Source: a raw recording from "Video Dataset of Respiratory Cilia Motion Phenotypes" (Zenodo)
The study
The authors built a large collection of high-speed videos of mouse trachea under different temperatures, drugs and ACE2 manipulation, as a benchmark for software that segments cilia and analyses their motion.

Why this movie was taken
It is one of 14 control movies, a room-temperature reference; nobody chose it for a particular event. It shows a live tracheal explant from a BALB/c mouse (6-10 weeks), in L-15 medium with 10% FBS, within 2 days of collection, with the ciliated edge seen from the side. Grey is label-free transmitted light (DIC), one focal plane; there is no fluorescent marker. The field is 64 µm wide (0.0998 µm per pixel). There are 125 frames, 8 ms apart, from 0 to 0.992 s, each the average of two raw frames (stated 250 frames/s), so very fast movement is blurred. No stimulus is recorded. Contrast is fixed, with no registration. Small motionless dark specks are probably dust in the optics; faint lines are camera pattern. The direction of the larynx is unknown.

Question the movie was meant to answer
What motion, if any, is visible along the tissue edge at 22 C without treatment, where is it, and does it repeat at a measurable rate?

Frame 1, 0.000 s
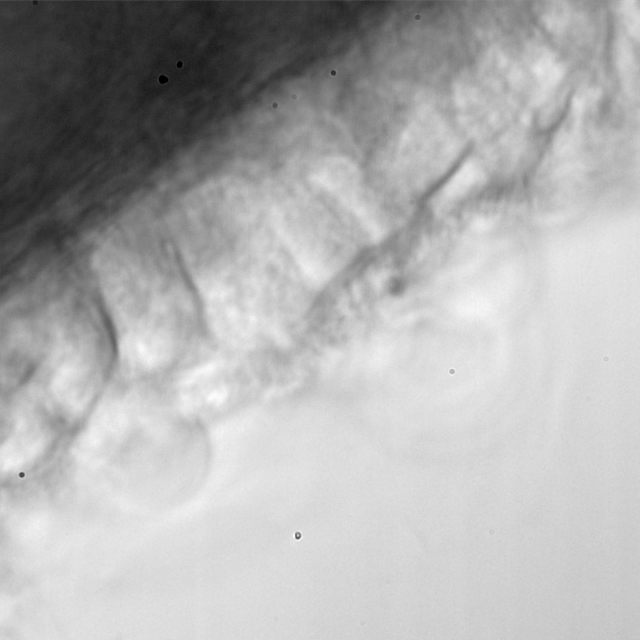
This is the lining of a mouse trachea seen edge-on, a pseudostratified epithelium in which multiciliated cells sit among secretory cells, with basal cells beneath. In a working airway, dynein motors burn ATP to slide the microtubule doublets of each cilium, bending it in a fast power stroke and a slower recovery stroke. Neighbouring cilia coordinate to carry mucus toward the larynx. Cooling slows this cycle; in other mouse preparations near room temperature it typically runs at several to about 15 beats per second, which 8 ms sampling can follow. This untreated explant at 22 C therefore tests whether its cilia still beat, where, and how regularly.

The epithelium still holds together as a layer roughly 20 µm thick: columnar cells meet along dark lateral borders, between the dense underlying tissue and the open medium. Along the middle of the apical edge, a finely streaked fringe a few micrometres deep is probably cilia, blurred by focus, overlap or movement. Further along, a smooth dome about 13 µm across bulges into the medium, bare of any obvious fringe; it may be a swollen or extruding cell, or a large bleb from explant stress. One frame cannot tell beating cilia from still ones.

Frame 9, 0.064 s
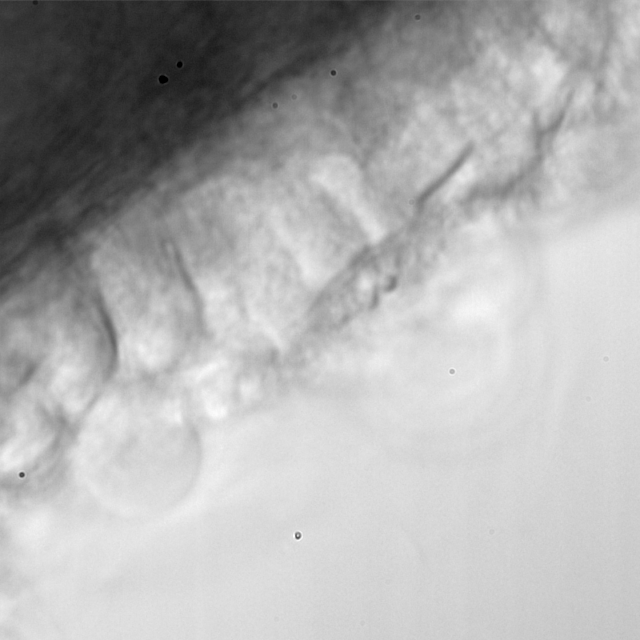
The cilia are alive and beating: within 64 ms the apical fringe rearranges while the lateral cell borders and the dense tissue beneath stay put, so the motion belongs to the cilia rather than to drift. In the middle patch, the loose, outward-reaching fringe draws in by about 0.03 s to a compact band with a sharper outer edge. Short, slanted dark elements then stand out near its margin, probably ciliary shafts or tips bunched in focus. Dynein-driven bending would sweep cilia down and through the focal plane in this way, but power and recovery strokes cannot yet be told apart. The fringe farther up the edge also changes shape, so more than one patch is active. No clear full repeat appears, so no rate can be given.

The smooth dome shifts about 1.5 µm along the edge, away from the middle patch, and looks rounder. It is probably soft and pushed passively by neighbouring cilia or the flow they create.

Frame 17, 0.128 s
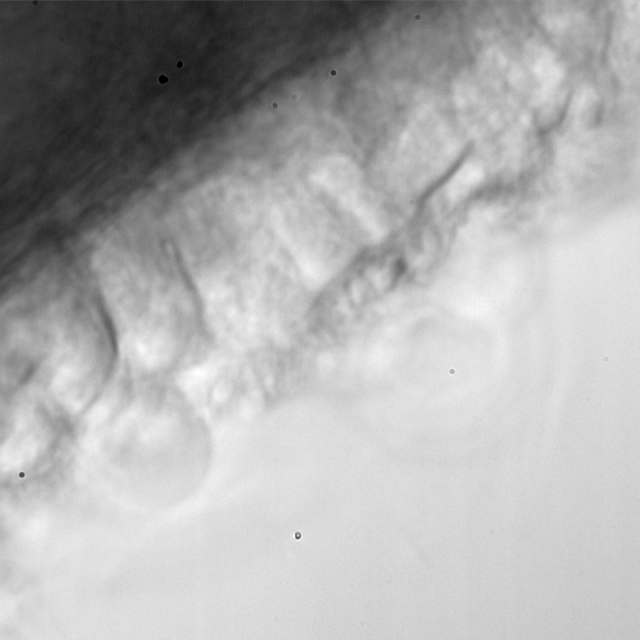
The cilia of the middle patch keep beating, but not in unison, as if neighbouring groups are at different points in their stroke. Near 0.07 s the part closer to the dome holds its compact, sharp-edged form, while a slanted shaft-like element, probably a cilium or small bundle, emerges at the outer margin farther from the dome. It stands out at 0.088 s, looks curved by 0.096 s, then loses definition. By 0.12 s the dark elements have gathered into a clump, and the fringe nearer the dome has loosened. Such staggering fits metachronal coordination, though no travelling wave can be followed yet. Lateral cell borders stay fixed.

The dome now reverses, moving about 1 µm back toward the middle patch, mostly after 0.1 s. This to-and-fro supports passive rocking by ciliary force or flow over a steady bulge or drift. Its return is incomplete, so a cycle longer than about 0.13 s (below roughly 8 Hz) is only a tentative guess.

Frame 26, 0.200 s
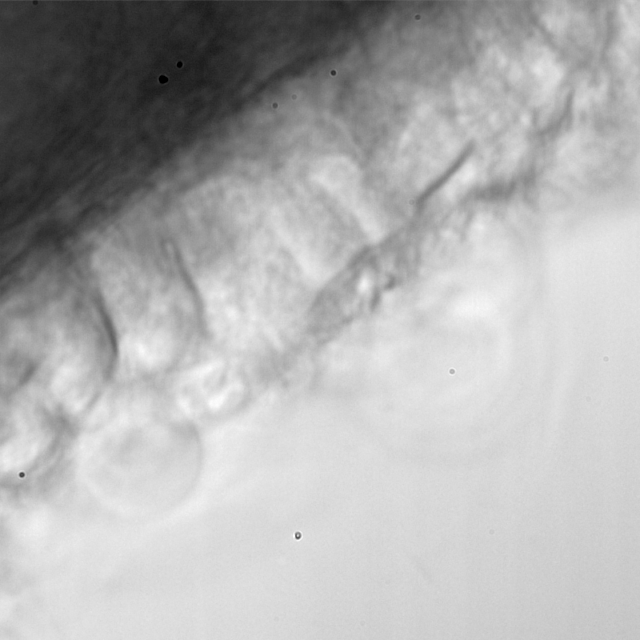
The cilia of the middle patch now return to a configuration seen earlier, the first hint of a repeating beat. Near 0.15 s the dark clump at the outer margin is densest, probably cilia overlapping in focus. It then breaks up and, by 0.18-0.19 s, slanted shaft-like elements stand out slightly nearer the dome while the fringe on that side tightens into a compact, sharper-edged band. A similar state appeared by about 0.06 s, suggesting a cycle near 0.13-0.15 s, or roughly 7 Hz. That is plausible for dynein-driven beating at 22 C, but one recurrence does not establish a rate.

Beyond the dome, on its other side, a dark oblique band sweeps across the base of the dome toward the middle patch near 0.10 s and again near 0.19 s. It is probably another ciliary group, partly hidden by the dome and repeating faster, after about 0.09 s.

The dome again moves almost 1 µm away from the patch and rounds up, but this swing is slower than its first. Its rocking may therefore have a longer interval than the middle patch. The soft, vesicle-like material beside it shifts the same way, supporting a push from ciliary force or flow. The power-stroke direction remains unresolved.

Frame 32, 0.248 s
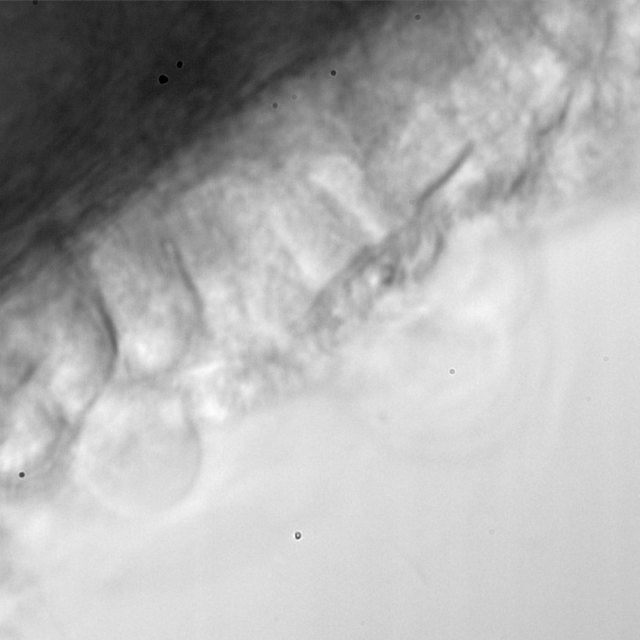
The cilia of the middle patch go through the same sequence as about one beat earlier, which strengthens the case for a repeating cycle. On the side away from the dome, a slanted shaft-like element, probably a cilium or small bundle, emerges by 0.216 s and becomes a curved, hooked form at the outer margin by 0.232-0.248 s. A similar emergence and curving occurred near 0.08-0.096 s, so the period is roughly 0.14-0.15 s, near 7 Hz, though this covers fewer than two full cycles.

The groups remain staggered: while those curved cilia stand out, the dark clump darkens again and the fringe nearer the dome, compact until about 0.216 s, loosens and reaches into the medium. This fixed order would suit metachronal coordination, but no continuous wave is visible. The loosening fringe blurs the outline of the vesicle-like material, probably by sweeping across it or deforming it. The dome barely shifts, though it looks less round; its next swing back is not yet clear.

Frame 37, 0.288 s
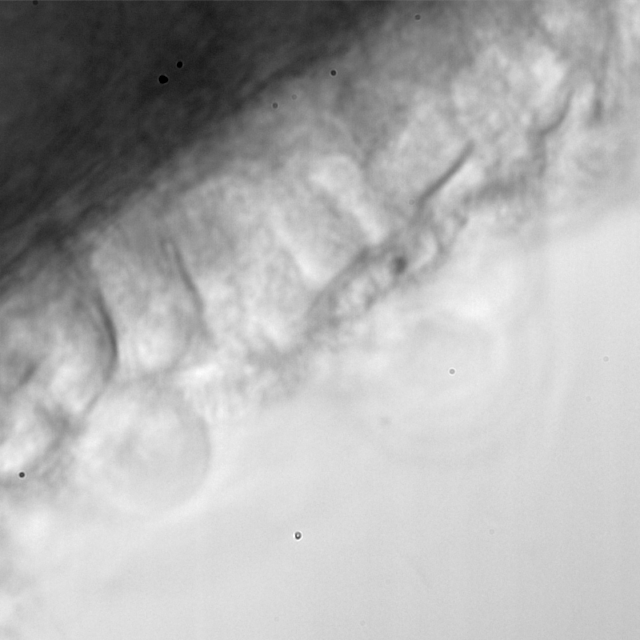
The cilia of the middle patch continue through the next stage of their beat, in the same order as before. On the side away from the dome, the curved element slides nearly 2 µm farther along the edge from 0.24 s while its outline softens, and the dark clump beside it tightens into one dense spot by 0.280-0.288 s. A similar sequence ended in a dense clump near 0.15 s, so this third landmark again gives about 0.14 s, or roughly 7 Hz. The steady slide could be a slow sweep of shafts or a local wave of phase passing through neighbours, so it does not yet identify the power stroke.

The dome makes its awaited swing, moving about 1 µm back toward the middle patch from 0.256 s. Its earlier return began after 0.1 s, so its interval is a little longer than the middle-patch beat. Beside it, the fringe shows fine parallel streaks pointing outward, probably neighbouring cilia at similar angles; their pattern matches the one near 0.11 s, a slower cycle of almost 0.18 s. Farther up the edge a separate shaft-like element sharpens, so that patch is also beating.

A faint particle, visible in the medium since about 0.25 s, drifts about half a micrometre outward and toward the dome, the first hint of flow.

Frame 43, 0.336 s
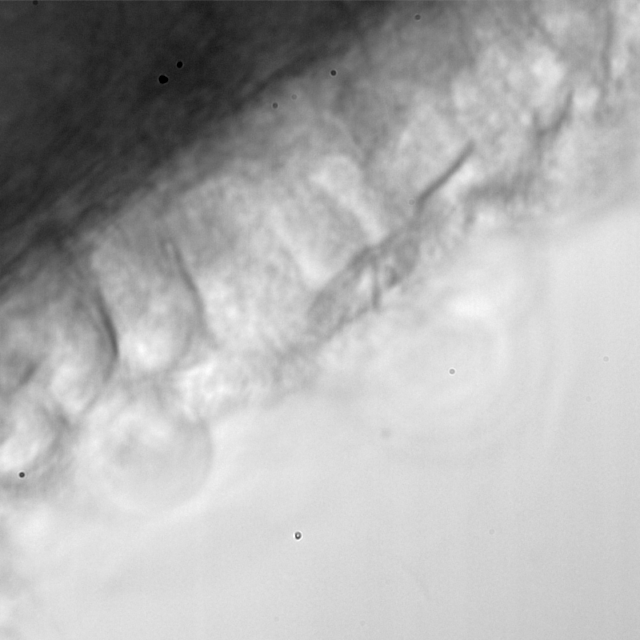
The cilia of the middle patch complete a second full cycle, so the beat now looks regular. The fringe nearer the dome tightens into a compact band with a sharp outer edge by 0.328-0.336 s, the state it held near 0.06 s and again near 0.19 s; intervals of about 0.13-0.14 s keep the estimate near 7 Hz. The dense clump persists to about 0.312 s, then breaks up, while a shaft about 4 µm long, probably a cilium or small bundle, emerges beside it from about 0.30 s. The shaft holds nearly the same place and angle for some 30 ms, perhaps a slower phase or a pause between strokes, although different cilia passing through focus could look similar.

The dome makes no clear swing away from the patch, which was due by now if it rocked at the ciliary period. That weakens the earlier link: its movement is less regular than the beat, perhaps because flow or several ciliary groups push it. Up the edge, the separate shaft-like element fades again, so that patch stays active.

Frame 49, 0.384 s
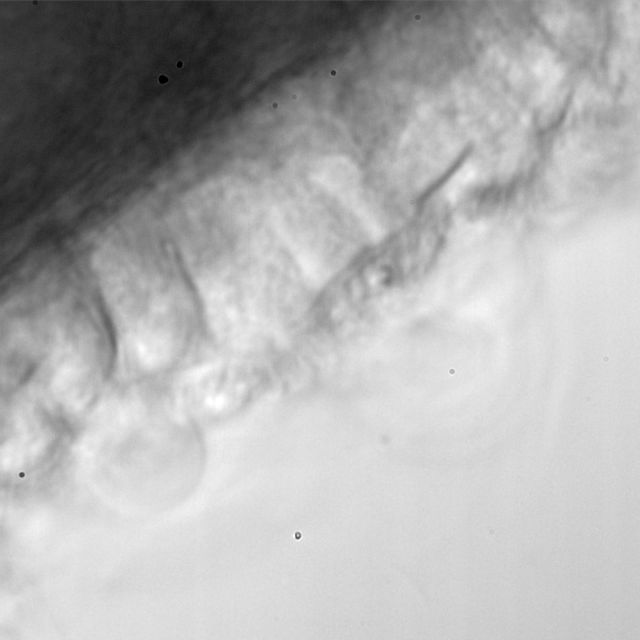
The cilia of the middle patch begin their third run through the same sequence, so the beat holds its rhythm. On the side away from the dome, slanted shafts emerge by 0.360 s and by 0.376-0.384 s form a row of near-parallel elements with curved outer ends, probably neighbouring cilia at similar stroke angles. Similar shafts emerged near 0.08 and 0.216 s, giving about 0.14 s per cycle, still close to 7 Hz. Just before this, the previous curved front had travelled about 5 µm away from the dome in some 0.12 s; its replacement by new shafts nearer the dome is quicker. Such a travelling front suits local metachronal coordination, although slow sweeping shafts could give the same picture.

The vesicle-like material beside the dome regains the form it had near 0.032 and 0.216 s, so the cilia sweeping it repeat after about 0.17-0.18 s, slower than the middle patch. The dome makes its overdue swing, about 0.6 µm away from the patch, and rounds up; it does not follow the middle-patch beat. Up the edge, a blurred dark band thickens, so that patch remains active. The straight dark rod at the cell surface stays still, so it is probably a border or fold, not a cilium.

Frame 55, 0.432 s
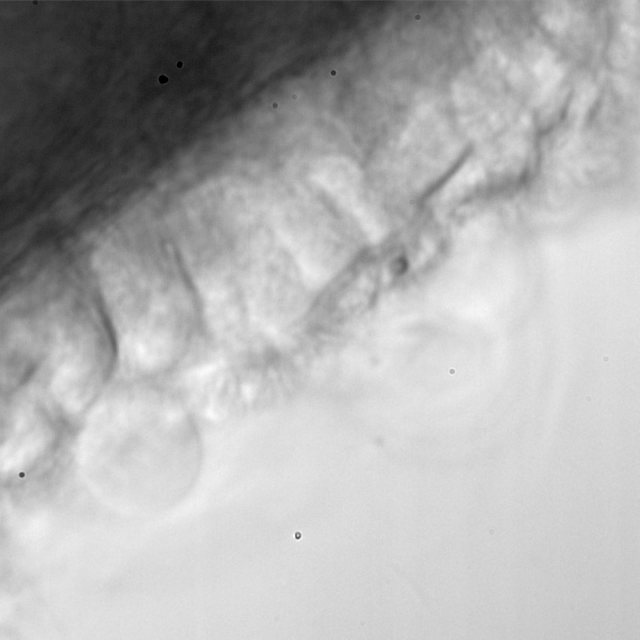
The middle-patch cilia carry their third cycle into the clump stage, so the beat holds its timing. The row of shafts on the side away from the dome merges into a dark outer margin by about 0.408 s and again slides away from the dome. The dark hook moves some 1.5-2 µm the same way and condenses into a dense spot by 0.424-0.432 s. Dense clumps near 0.15 and 0.288 s make the intervals about 0.14 s, still roughly 7 Hz. Its rounded form leaves open that it is a small granule moved by cilia rather than crossing shafts.

The neighbouring groups keep slower time. Beside the dome, fine outward streaks return from about 0.416 s, but the pattern best matches the one near 0.256 s, again about 0.176 s earlier. Up the edge a blurred band sharpens into a thin curved shaft near 0.41 s, as it did near 0.23 s. Local groups therefore probably beat at their own rates, about 5.6 Hz on either side of this 7 Hz patch. The dome rounds up with little sideways swing.

The faint particle in the medium drifts about 0.6 µm toward the dome, possible evidence of ciliary flow, though oscillation or background drift could explain it.

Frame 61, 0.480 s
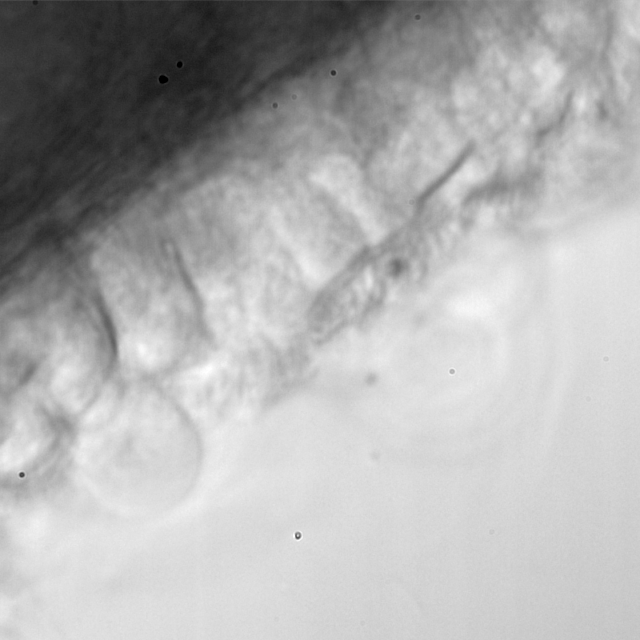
The middle-patch cilia complete their third cycle, so the rhythm now holds over several beats. The fringe nearer the dome draws in between about 0.456 and 0.480 s to its compact, sharp-edged form, as near 0.06, 0.19 and 0.33 s, giving about 0.14 s per beat, still near 7 Hz. On the far side, the looped outer margin collapses by about 0.464 s and a row of short, near-parallel shafts emerges by 0.472-0.480 s, probably the start of the next cycle there. Up the edge, the thin curved shaft broadens into a blurred band.

The dense spot blurs near 0.456-0.464 s but returns, still round, within about 0.5 µm of its place. This favours a granule held among the cilia over crossing shafts, so it is a weaker beat marker than I assumed.

Two particles in the medium move 1.4-1.8 µm outward and toward the dome, mostly after 0.456 s, while the tissue stays put. The nearer one moves slightly farther, which suits pulsed ciliary flow, but whether this is net transport or an oscillation is unresolved.

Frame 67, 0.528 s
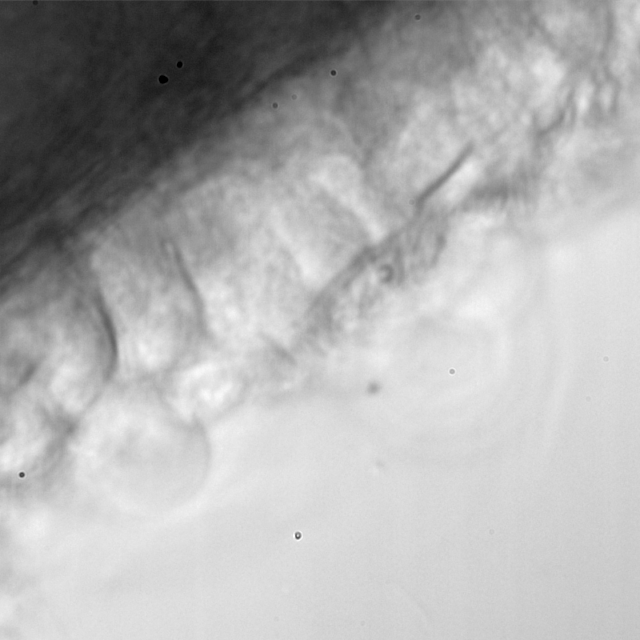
The middle-patch cilia enter a fourth cycle with the same timing. On the side away from the dome, the short shafts spread into a row of near-parallel, curved elements reaching outward by 0.512-0.528 s. That matches 0.384 s and again gives about 0.14 s per beat, near 7 Hz. The compact fringe nearer the dome loosens from about 0.496 s, keeping the stagger between groups.

The dense spot shifts about 1 µm toward the dome and opens into the hook seen at 0.384 s. It therefore follows the beat better than I suggested last time, although a curled cilium and a granule changing focus remain possible.

Both particles in the medium move almost another 1 µm outward, mostly before 0.512 s, then slow. Their drift along the edge toward the dome nearly stops, so flow fluctuates from moment to moment. The dome's facing margin bulges about 0.8 µm toward the patch while the vesicle-like material draws back, so the two still do not move together.

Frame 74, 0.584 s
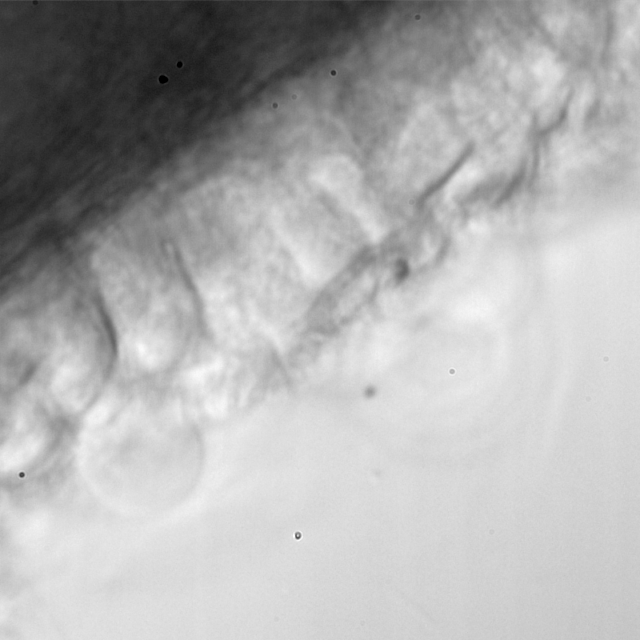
The middle-patch cilia reach the clump stage of their fourth cycle on time. On the side away from the dome, the row of shafts collapses between 0.544 and 0.560 s, and the hook condenses into a dense body that ends about 1.7 µm farther from the dome. Clumps at 0.15, 0.288, 0.432 and now about 0.57-0.58 s give 0.14 s per beat, near 7 Hz. Whether granule or crossing shafts, this body is carried by the beat.

The neighbouring groups do not share that rate. Up the edge the band again sharpens into a curved shaft by 0.584 s, but 0.176 s after its last sharpening near 0.408 s. Beside the dome, the fringe and the vesicle-like material repeat at nearly the same slow interval, about 5.6 Hz. Across the base of the dome, the dark band on its other side still passes every 0.09 s. Groups tens of micrometres apart thus keep different times, so coordination here is local.

The near particle in the medium stays put until about 0.568 s, then moves roughly 0.6 µm, mainly toward the dome. This stop-and-go suggests uneven flow driven by the cilia, though one pause cannot establish its rhythm. The dome rounds up, withdrawing its bulged margin.

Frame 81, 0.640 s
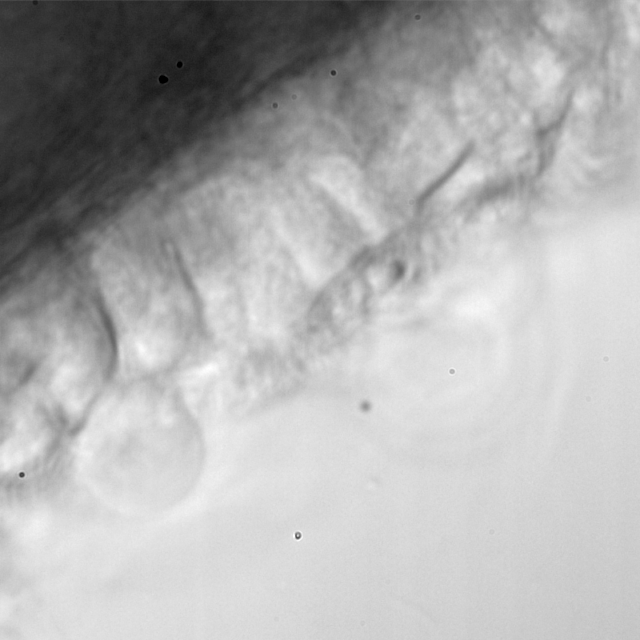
The middle-patch cilia complete their fourth cycle and begin a fifth without losing rhythm. The fringe nearer the dome is compact and sharp-edged by about 0.600-0.608 s, then loosens into beaded, outward-reaching shafts. Compact states at 0.06, 0.19, 0.33, 0.48 and now 0.61 s average just under 0.14 s per beat, a little over 7 Hz. On the far side, the dark front slides about 3 µm away from the dome between about 0.576 and 0.608 s, as it did in earlier beats; the looped margin then collapses and short shafts replace it by 0.624 s. Up the edge, the curved shaft broadens into a band, in its own slower cycle. Beyond that band, fine curved parallel streaks suggest another group of cilia.

The dense body stays within about 0.5 µm while shafts change around it, again favouring a granule or persistent tangle.

The near particle moves about 1.5 µm, as much along the edge toward the dome as outward; the farther one moves about 0.7 µm and changes focus. With the earlier steps, this is a net drift oblique to the epithelium rather than an oscillation, but whether cilia alone drive it is not shown.

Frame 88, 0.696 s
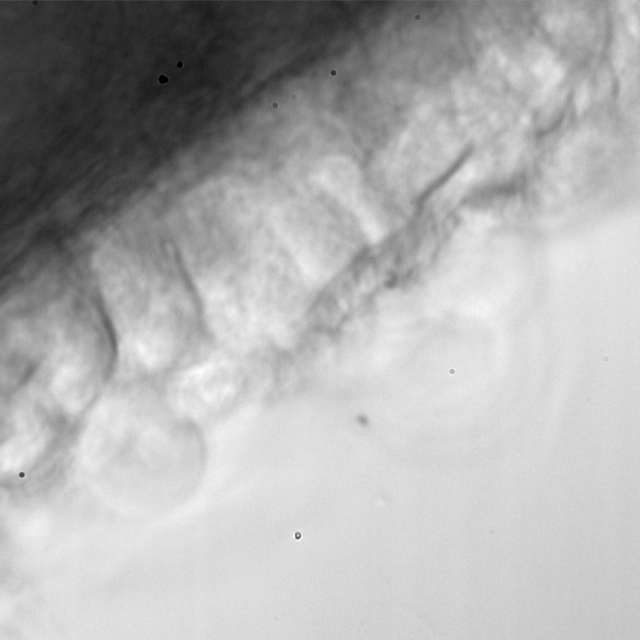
The middle-patch cilia go through their fifth cycle on schedule. On the side away from the dome, shafts lengthen into a row of near-parallel, outward-curving elements by 0.656-0.680 s, then merge into the outer margin by 0.696 s. Similar rows near 0.38 and 0.52 s again give about 0.14 s per beat, near 7 Hz. The dense body opens into the same hook by 0.672 s and ends about 1.2 µm away, mainly toward the dome; whatever it is, the beat carries it. Nearer the dome, the fringe draws off the vesicle-like material, leaving its rounded outline clear against the dome. Up the edge, the blurred band darkens.

The near particle slows between 0.648 and 0.672 s, then speeds up, ending about 1.4 µm farther outward and toward the dome. The farther one moves about 2 µm, mostly outward. The particle farther from the cilia thus moves more, which weakens a simple picture of flow fading with distance; eddies or different depths could explain it.

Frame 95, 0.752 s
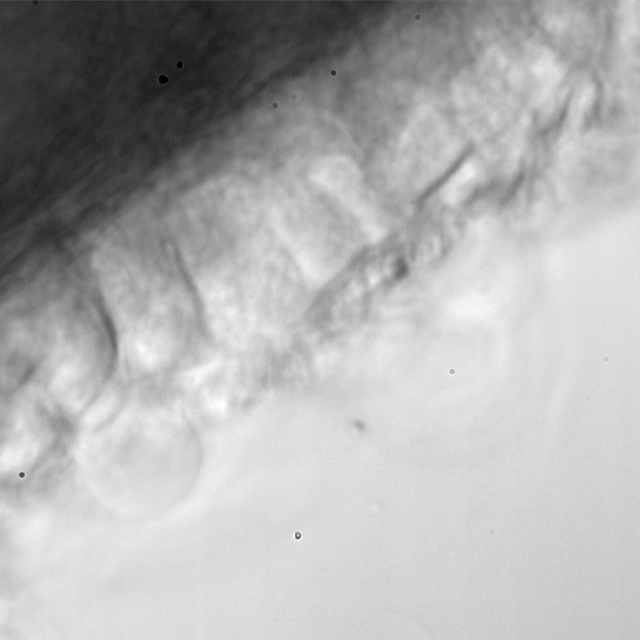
The middle-patch cilia carry their fifth cycle through the clump stage, still near 7 Hz. On the side away from the dome, the hook condenses by about 0.720-0.736 s into a dense body that has shifted some 1.5 µm away from the dome and toward the cells. The looped shafts at the outer margin are still open at 0.752 s, later in this beat than the collapses near 0.464 and 0.608 s would predict, so this cycle is running slightly long.

The group up the edge keeps its own time: its blurred band lasts to about 0.736 s and sharpens into curved shafts by 0.744-0.760 s, about 0.176 s after the last time, as in its earlier cycles. It is slower than the middle patch rather than late within a shared rhythm. Beside the dome, outward streaks return from about 0.736 s and cross the vesicle-like material; this pattern last appeared near 0.568 s, so that group also stays near 5.6 Hz. The dome rounds up with little net movement.

Both particles in the medium slow sharply, moving only about 0.6-0.9 µm, mainly toward the dome. Flow is therefore unsteady, but these pauses do not yet match the beat.

